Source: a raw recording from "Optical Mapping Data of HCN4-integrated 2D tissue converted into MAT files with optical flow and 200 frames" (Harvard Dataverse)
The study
A deposit of 25 high-speed optical mapping recordings of cultured 2D cardiac tissue described as HCN4-integrated (HCN4 is a pacemaker channel), shared with computed optical-flow variables (not shown here). The project README lists neonatal rat ventricular cardiomyocytes and calcium imaging; both are inferred to apply.

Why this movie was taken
It is one recording of the series, not chosen for its content. File-name code 0 is undocumented (perhaps dish or camera position), and it is unconfirmed that this position held living, labelled tissue. Single panel. Grey is the authors' normalised signal: brighter means higher intracellular calcium (inferred). It shows change over time, not anatomy or single cells; dark grey can be resting tissue or no tissue. The baseline was removed, apparently by temporal high-pass filtering, so any dip after a bright phase may be a filter effect. A 3 x 3 pixel spatial filter is listed. Each of 300 frames averages 2 stored frames (201-800 of 4000); 164 x 164 px enlarged 2x, fixed contrast. Fine grain and faint whole-field flicker are probably instrument noise. Frame rate, scale, indicator, HCN4 cell location, pacing and drugs are unknown.

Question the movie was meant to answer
Does the signal change beyond noise during this excerpt, and if so, where, when and in what spatial pattern?

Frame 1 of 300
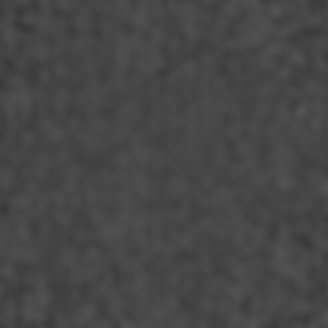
The system is probably a cultured sheet of neonatal rat ventricular cardiomyocytes that includes HCN4, although living, labelled tissue at this position is unconfirmed. In such sheets, an action potential opens L-type calcium channels, and the entering calcium triggers ryanodine receptors to release much more from the sarcoplasmic reticulum. Cytosolic calcium rises quickly and the myofilaments contract, then SERCA and the sodium-calcium exchanger clear it more slowly. Gap junctions pass depolarising current to neighbouring cells, so a beat normally crosses the sheet as a calcium wave with a sharp front and a longer tail. HCN4 carries the inward funny current, which opens on hyperpolarisation and pushes resting cells toward threshold; cells expressing it could act as a local pacemaker if they can drive the quiescent myocytes around them.

The recording asks whether calcium rises here beyond noise, and whether any rise starts at a focus, travels, re-enters or appears everywhere at once.

At this moment no calcium wave is evident: the field is uniformly low, with only faint mottling of the size expected from filtered noise and no front or gradient. That fits a sheet in diastole between beats, but equally quiescent, uncoupled or absent tissue, since the normalised signal hides resting calcium and anatomy.

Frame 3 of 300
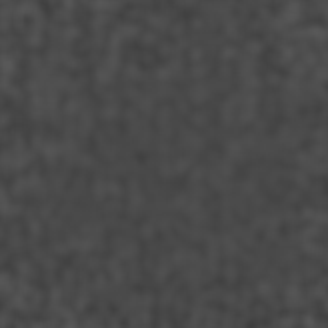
The sheet shows no calcium release that can be told from noise over these three frames. The faint mottling is mostly redrawn from one frame to the next; the part that carries over, about a third, is what temporal smoothing of noise leaves. No patch persists, grows or passes its brightness to neighbouring tissue, as cells would if they were firing and recruiting others through gap junctions. The very slight lift across the whole field is no larger than the expected flicker, so it does not count as synchronous calcium entry.

If living myocytes are here, they are probably still between beats, with SERCA and the sodium-calcium exchanger holding cytosolic calcium low. HCN4 cells could be depolarising toward threshold at this time without any sign in the signal, because the funny current is carried by sodium and potassium and a calcium readout would largely miss it until an action potential fires. Three frames are too few to separate a diastolic pause from a silent or empty position.

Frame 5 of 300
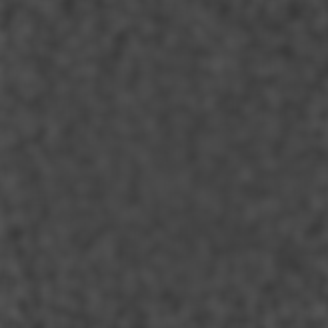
The sheet still shows no calcium release above noise. The field dims very slightly as a whole, and the mottling is redrawn, with no patch lasting all three frames or spreading into its surroundings. A beat would look different: myocytes release calcium quickly and clear it over a longer time, so a strong beat should stand well clear of the mottling and pass to neighbouring cells, although the baseline filter may cut its tail short.

The faint dimming undoes the small lift noted earlier. That reversal alone does not prove flicker: places bright at frame 3 tend to be dark at frame 5, so the filter probably pulls any excursion back within two or three frames. The small size of the change is the better reason to call it flicker. It should not be taken as SERCA and the sodium-calcium exchanger clearing calcium after a beat, because no clear calcium rise came before it. Resting myocytes between beats remain a plausible guess, but a silent or empty position would look the same.

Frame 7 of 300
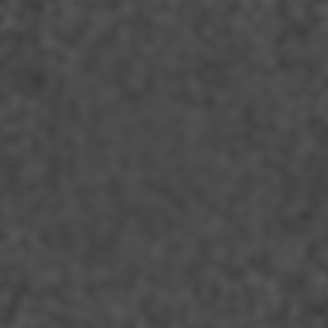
The sheet still shows no calcium release that stands clear of noise. The whole field brightens very slightly over these frames, but by about as much as the earlier flicker, and no region leads. Tissue excited from a local pacemaker would normally brighten first near that site and then in neighbouring cells, unless conduction crossed the field within one frame. Even in that case, a strong release through ryanodine receptors should lift the signal well above the mottling, which here simply rearranges again.

A slow, shared calcium rise cannot be excluded, and the baseline filter would probably flatten one. A fall back over the next frames would therefore not settle the matter; only a change much larger than the flicker, or one with spatial order, would point to myocytes firing. For now, resting myocytes and a position without active tissue remain equally compatible with the signal.

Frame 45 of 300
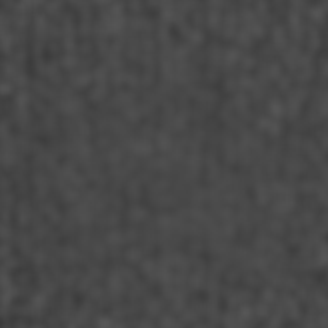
The sheet still shows no calcium release above noise across this longer stretch. The slight brightening noted at frame 7 did not build: the field dims again and then keeps moving up and down, with its largest single lift at frame 19, brief and still under 0.02 normalised units. No patch of tissue stays bright, and no front passes between neighbours. Flicker is the better reading, although the baseline filter would also hide a slow shared rise in calcium.

The longer silence makes rapid, continuous activity less likely. A re-entrant wave circling within this field would keep some myocytes rising or recovering at nearly every moment, and none are seen. In other neonatal rat monolayers, activity faster than 3 beats per second was taken as re-entrant (PMC4452796). A slow pacemaker remains possible: HCN4 cells may be depolarising toward threshold, or may be too few or too weakly coupled to drive the myocytes around them. Because the frame interval is unknown, this quiet period could still be a single diastole, and an empty or unlabelled position would look the same.

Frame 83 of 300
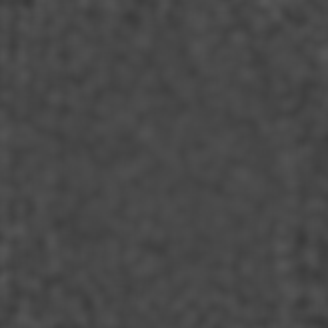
The sheet remains without detectable calcium release through frame 83. No patch of myocytes brightens and holds its signal, no front crosses the field, and no dip appears of the kind that the baseline filter could leave after a beat. The mottling is stronger toward the margins, about twice as strong in the corners as in the centre, but its grain is the same size everywhere and it is redrawn there too. That points to noise amplified where less light was collected, and away from local calcium sparks or waves in marginal cells, which would follow the cells and not the geometry of the field.

More than a quarter of the excerpt has now passed without a recognisable beat, which further weakens the case for fast pacing or sustained re-entry in this field. If living myocytes are present, they are probably still at rest, with any HCN4 cells yet to bring them to threshold. With the frame rate unknown, one long diastole, a quiescent sheet and an empty position still cannot be told apart.

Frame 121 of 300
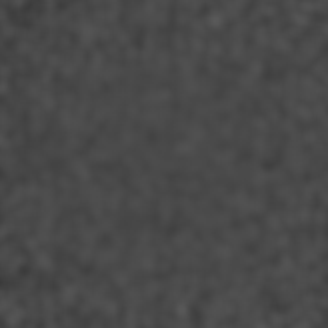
The sheet still shows no calcium release above noise through frame 121. The whole field shifts only within its usual flicker, and the marginal mottling keeps reshuffling without a patch that persists or recruits its neighbours. Every frame up to here is equally silent, so no brief strong beat is hidden in the gaps. A weak or slow transient could still be lost, because the filter would remove much of the slow decay left while SERCA and the sodium-calcium exchanger clear calcium.

How telling this silence is depends on the unknown frame rate. About 240 stored frames have passed; at the 100 to 1000 frames per second common in other optical mapping work, that is roughly 0.2 to 2.4 seconds. Spontaneous neonatal rat cultures often beat about once or a few times per second, so at the fast end of the camera range this could be a single diastole, while at the slow end it would suggest quiescent myocytes, pacemaker cells failing to drive them, or no labelled tissue.

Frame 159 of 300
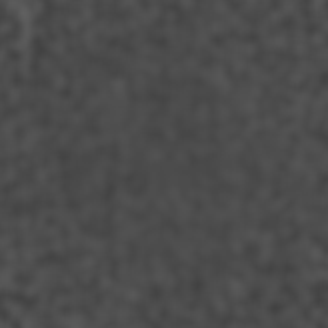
The sheet shows no propagated calcium release past the midpoint of the excerpt, but frame 159 brings the largest whole-field lift so far, more than three times the typical size of the flicker. It is still only about 0.02 normalised units. All regions rise together from the frame before, the corners more than the centre, which is how the ordinary flicker is distributed. A beat shared by coupled myocytes could also appear everywhere at once if conduction crossed the field within one frame, but a strong release through ryanodine receptors should be far larger.

One corner of the field is slightly brighter at frame 153, and a faint narrow streak lies there at frame 159. The two differ in shape, and their contrast does not exceed the strongest mottling of an ordinary frame. A few myocytes leaking calcium from the sarcoplasmic reticulum could look like this, but marginal noise is likelier. If an excitation wave were entering from that corner, neighbouring cells should brighten strongly and in sequence over the next frames.

Resting myocytes and an inactive or empty position remain indistinguishable.

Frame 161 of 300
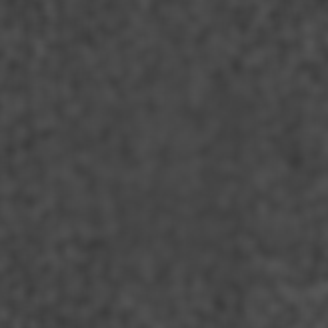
The sheet still shows no calcium release above noise, and the possible wave entry from the corner raised at frame 159 is not supported. The streak there loses its shape by frame 160, leaving a weak, irregular patch, and has merged into the mottling by frame 161; the neighbouring tissue never brightens in sequence. Myocytes excited through gap junctions would have carried the signal inward, and even a few cells leaking calcium from the sarcoplasmic reticulum would probably fade in place rather than change shape, so noise is the better reading.

The unusually large whole-field lift of frame 159 is gone at once: the field is back near its average at frame 160 and slightly below it at frame 161. The filter would shorten a real transient too, but a lift this small, confined to one frame and without spatial order, is better read as flicker than as a beat cleared by SERCA and the sodium-calcium exchanger. A faint patch near the opposite corner at frame 161 is no stronger than earlier marginal mottling, and would matter only if it recruited its neighbours.

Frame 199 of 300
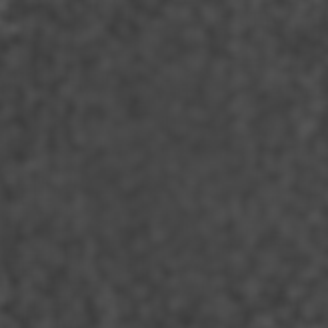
The sheet still shows no calcium release above noise through frame 199. The faint patch noted near one corner at frame 161 does not grow into a calcium wave: later brightening there is weak and differently shaped, and it recruits no neighbours. Other marginal patches also come and go without a front or a decaying tail.

The baseline filter limits what this silence means. The fluctuations that survive last only a few frames, so steady resting calcium or a slow shared drift would be invisible. In other neonatal rat monolayers at room temperature, calcium takes about 65 ms to rise (PMC5943481). With a slow camera, that is only a few frames and a strong beat should survive; with a fast camera, the rise itself spans tens of frames and would be much reduced. The silence therefore argues against strong propagated beats, less firmly against weak ones.

About 400 stored frames have now passed, or roughly 0.4 to 4 seconds at the rates considered earlier. If living myocytes are present, HCN4 cells may be failing to supply enough current to the coupled tissue around them, but a long diastole or an empty position remains possible.

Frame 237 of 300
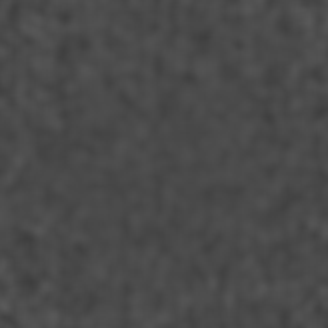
The sheet still shows no calcium release above noise through frame 237. A small spot near one corner at frame 205 is brighter than the mottling around it, but it has faded by the next frame and recruits no neighbours, so it does not count as a focus or a local calcium wave; spots as strong turn up in scattered places elsewhere in the field. The very slight overall lift at frame 237 is within the usual flicker.

Contraction gives a second, weaker clue. Shortening myocytes drag uneven dye or tissue edges across the camera, which often leaves paired bright and dark outlines in a normalised signal. None appear, which fits tissue that is not beating, although an uncoupling drug, if used, would remove this sign.

About 475 stored frames have now passed, roughly 0.5 to 4.7 seconds at the rates considered earlier. Quiescent myocytes that HCN4 cells are not driving, a long diastole and an empty or unlabelled position all remain possible.

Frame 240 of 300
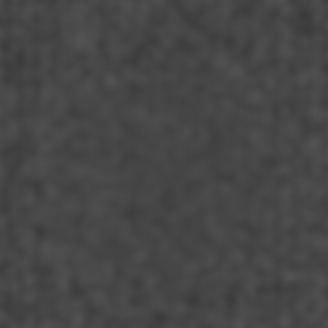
The sheet still shows no calcium release above noise through frame 240. The whole field dims slightly from frame 237, undoing the small lift noted there. Because no transient came before it and both changes are of flicker size, this gives no evidence of SERCA and the sodium-calcium exchanger clearing calcium, or of a filter dip after a beat.

The mottling is largely redrawn at each of these consecutive frames, with only the brief carry-over expected of filtered noise. No patch holds its place and fades as strongly firing myocytes would, and none shifts steadily into its neighbours, as excitation passing through gap junctions would. Three more frames add little to the length of the silence, so quiescent myocytes not driven by HCN4 cells, a long diastole and an empty or unlabelled position all remain possible.

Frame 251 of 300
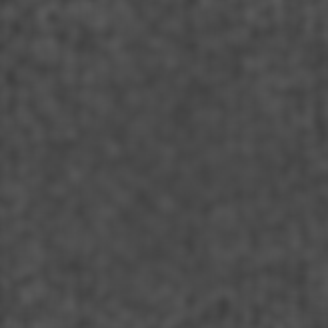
The sheet still shows no calcium release above noise through frame 251. The whole field brightens very slightly up to frame 247, dims by frame 249 and then jumps up at frame 251, in the sharpest frame-to-frame rise so far. The level it reaches is still below that of frame 159, and about 0.02 normalised units. Every part of the field rises in the same frame, so no region leads, as tissue near an HCN4 focus should. Myocytes sharing a strong release through ryanodine receptors would be expected to brighten far more, so flicker is the better reading.

The mottling near one margin changes most, but its patches do not keep their shape or recruit neighbouring tissue, which gives no support for a local HCN4-driven focus there. About 500 stored frames have now passed without a recognisable beat. Quiescent myocytes, a long diastole and an empty or unlabelled position all remain possible.

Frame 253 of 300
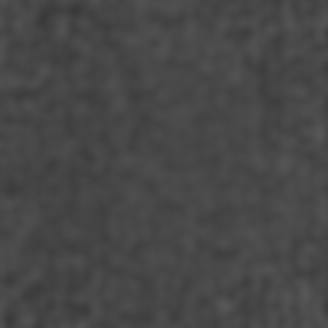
The sheet still shows no calcium release above noise through frame 253. The whole field stays raised at frame 252 and dims at frame 253, so the lift at frame 251 lasts two frames. It never left the range of the flicker, so the dimming does not show myocytes clearing calcium or a filter dip after a beat.

All regions dim in the same frame, one side somewhat more than the rest. Tissue relaxing behind a travelling wave would usually recover in the order it was excited, but the lift had no order to follow, so the uneven dimming is better read as flicker, which is generally stronger toward the margins. It gives no hint of a beat that started at an HCN4 focus. Near one margin, a faint spot at frame 252 and another close by at frame 253 differ in shape and recruit no neighbours, so they do not count as a local calcium wave. Quiescent myocytes, a long diastole and an empty or unlabelled position all remain possible.

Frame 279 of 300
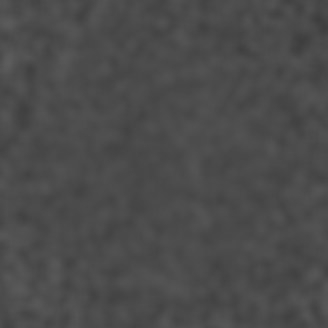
The sheet still shows no calcium release above noise through frame 279. The whole field ends slightly brighter than at frame 253, and has a similar brief lift at frame 267, but neither exceeds its usual flicker and no region leads or forms a front. Toward the margins, where the signal changes most, faint patches appear in different places and shapes. The strongest small spot of the excerpt so far lies at one edge at frame 275; the same place was dark two frames earlier and the spot has faded two frames later without recruiting its neighbours. Firing myocytes would instead pass excitation on through gap junctions, so an isolated spot among thousands of fluctuating points is more likely a chance extreme than a calcium spark or local wave.

About 560 stored frames have now passed, roughly 0.6 to 5.6 seconds at the rates considered earlier. At the slow end, most spontaneously beating neonatal cultures would have fired by now, so living tissue here would probably be quiescent, perhaps because coupled resting myocytes draw off the current from HCN4 cells before they reach threshold. At the fast end, one diastole still suffices, and an empty or unlabelled position would look the same.

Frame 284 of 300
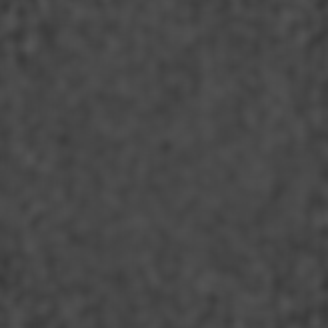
The sheet still shows no calcium release above noise through frame 284. The whole field ends very slightly dimmer than at frame 279, undoing the lift noted there. No region recovers in an order that would trace a wave, and no transient came before, so the dimming gives no sign of myocytes clearing calcium through SERCA and the sodium-calcium exchanger; its size is that of flicker.

These six frames are consecutive, so no strong, fast beat slipped between them. Near one margin the mottling is largely redrawn at each frame, and a small dark spot at frame 283 is already fading at frame 284. Resting myocytes have little cytosolic calcium to lose, so so brief and local a dip is more likely noise than cells recovering. Any HCN4 cells present have not visibly brought neighbouring tissue to threshold. Quiescent myocytes, a long diastole and an empty or unlabelled position all remain possible.

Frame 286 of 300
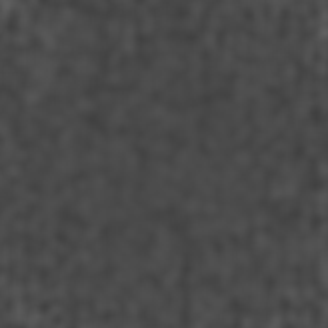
The sheet still shows no calcium release above noise through frame 286. The whole field ends very slightly brighter than at frame 284, by about as much as earlier lifts. No region leads the change, so there is no sign of excitation spreading from an HCN4 focus. These three frames are consecutive. If the lift were the foot of a strong shared upstroke, myocytes releasing calcium through ryanodine receptors should brighten far more over the next frames; a fall back would rule that out, though not a weak or slow rise that the filter would flatten.

Toward one margin, the faint patches take new shapes and none recruits its neighbours. A faint, straight dark line seen near another margin at frame 286, and already at frame 285, follows one camera column and dims the same column on the opposite side too. It is therefore more likely column noise than a boundary between cells or a line of conduction block, which could only show beside active tissue. Quiescent myocytes, a long diastole and an empty or unlabelled position all remain possible.

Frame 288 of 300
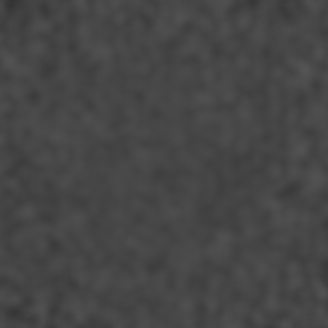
The sheet still shows no calcium release above noise through frame 288, and the lift at frame 286 was not the foot of a strong shared upstroke. The whole field dims slightly at frame 287 and again at frame 288, whereas myocytes releasing calcium through ryanodine receptors would have kept brightening. The filter would pull back a weak real rise in the same way, so the fall alone does not identify flicker; the small size of the change and its lack of spatial order favour it. Nothing here shows SERCA and the sodium-calcium exchanger at work.

The straight dark line seen at frame 286 has gone and turned slightly bright in part at frame 287, which weakens any reading of it as a cell boundary or other fixed tissue feature. A small dark streak near another margin at frame 288 lies where the signal was faintly bright at frame 286. Cells recovering from a beat could in principle leave that sequence, but the brightening was no stronger than ordinary mottling, so a filter rebound of noise is likelier. Quiescent myocytes, a long diastole and an empty or unlabelled position all remain possible.

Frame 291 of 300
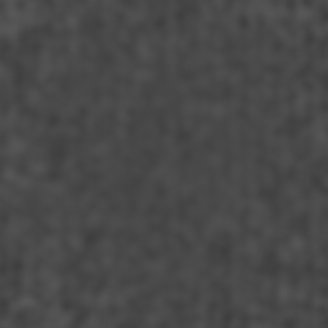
The sheet still shows no calcium release above noise through frame 291. The whole field ends very slightly brighter than at frame 288, within the range of earlier lifts. One side looks marginally brighter at frames 290 and 291, but its patches change shape between the two and the brightness does not advance into the centre. Myocytes excited by a wave entering there would release calcium strongly through ryanodine receptors and bring in their neighbours through gap junctions, so uneven flicker is the better reading. It would need to strengthen and move inward over the remaining frames to count as activity.

The small dark streak at frame 288 is gone by frame 289, which supports reading it as noise, not cells recovering from a beat. Quiescent myocytes that HCN4 cells are not driving, a long diastole and an empty or unlabelled position all remain possible.

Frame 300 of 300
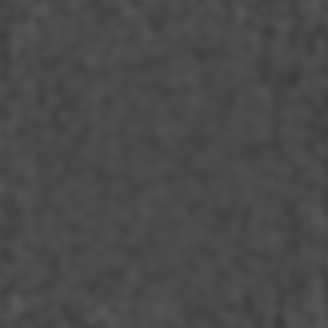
The sheet ends the excerpt without any calcium release that stands clear of noise. The marginal brightness along one side at frames 290 and 291 neither strengthens nor moves inward: by frame 293 its patches have dissolved into new mottling. Myocytes carrying a wave through gap junctions would have recruited the centre, so uneven flicker is the better reading.

The answer for this position is therefore negative for strong activity across all 300 frames: no focus, travelling front, re-entry or strong synchronous beat appears. The limit is the filter, which would flatten a weak beat, or one whose rise and decay last tens of frames. The whole excerpt covers 600 stored frames, roughly 0.6 to 6 seconds at the rates considered earlier. If living myocytes are here, they probably stayed at rest, with any HCN4 cells not bringing them to threshold. This does not show that HCN4 pacing failed, because a long diastole, a drug, or an empty or unlabelled position would look the same. The frame rate, the unfiltered signal, a resting fluorescence image and a response to a paced stimulus would help separate these.

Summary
The system is probably a sheet of neonatal rat ventricular cardiomyocytes with HCN4, though living, labelled tissue at this position is unconfirmed. In such sheets, HCN4's inward funny current can depolarise cells to threshold. L-type channel entry then triggers ryanodine receptor release, gap junctions recruit neighbouring cells, and SERCA and the sodium-calcium exchanger clear the calcium more slowly.

None of this cycle became visible. From frame 1 to frame 300 (600 stored frames; roughly 0.6 to 6 seconds if the camera ran at 100 to 1000 frames per second, which is assumed), no cells showed calcium release above noise. Whole-field lifts came and went within a few frames; the largest, at frame 159, was only about 0.02 normalised units and lasted one frame. Local patches at frames 153–161, 205, 275 and 290–291 changed shape or vanished without recruiting neighbours. Any living myocytes probably stayed at rest, but a long diastole, a drug, or an empty or unlabelled position would look the same.

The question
No change beyond noise was found in any of the 300 frames, so there is no where, when or spatial pattern of activity to report. No region stood out from its own fluctuations, and no focus, front, re-entrant circuit or decaying tail appeared. Three other recordings of the series behave almost identically, with the same spread, timing and margin-to-centre pattern, so nothing here marks this position as active.

The movie answers the question partly. It argues against strong propagated beats. Artificial waves with a neonatal-like rise and decay, added to the recording, stood out once they reached about 0.15 to 0.5 normalised units before filtering, depending on the assumed frame rate and filter. Weaker or slower changes could be lost, because the filter suppresses changes lasting tens of frames and pulls any excursion back within two or three; a quick reversal therefore does not by itself prove flicker. The movie cannot say why the signal is silent.

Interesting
1. No beat appears across the excerpt. Pacemaker cells may supply too little current to drive the coupled resting myocytes (source-sink mismatch); in other neonatal rat cultures, pacemaker spheroids drove the surrounding sheet better when less coupled to it (PMC6864514). Confidence is low, because the time scale and the presence of tissue are unknown. Resting fluorescence, the frame rate, the unfiltered signal and the remaining stored frames should come first; then a paced stimulus would test excitability, and ivabradine on a beating dish would test dependence on the funny current.

2. The margins fluctuate more strongly than the centre, about twice as much in the corners, with the same grain size. The whole-field flicker is also stronger there, and the pattern recurs in the three other recordings. Dim light amplified by normalisation is likelier than calcium sparks or patchy cell cover; I am fairly confident of that. Raw intensity, a dye-free dish, and ryanodine or tetracaine would separate these: only real release should fall with the drugs.

3. No paired bright and dark outlines of contraction appear, which fits tissue that is not shortening. Confidence is low, since an uncoupling drug or absent tissue would do the same. Brightfield imaging before and during pacing, together with the drug record, would test it.

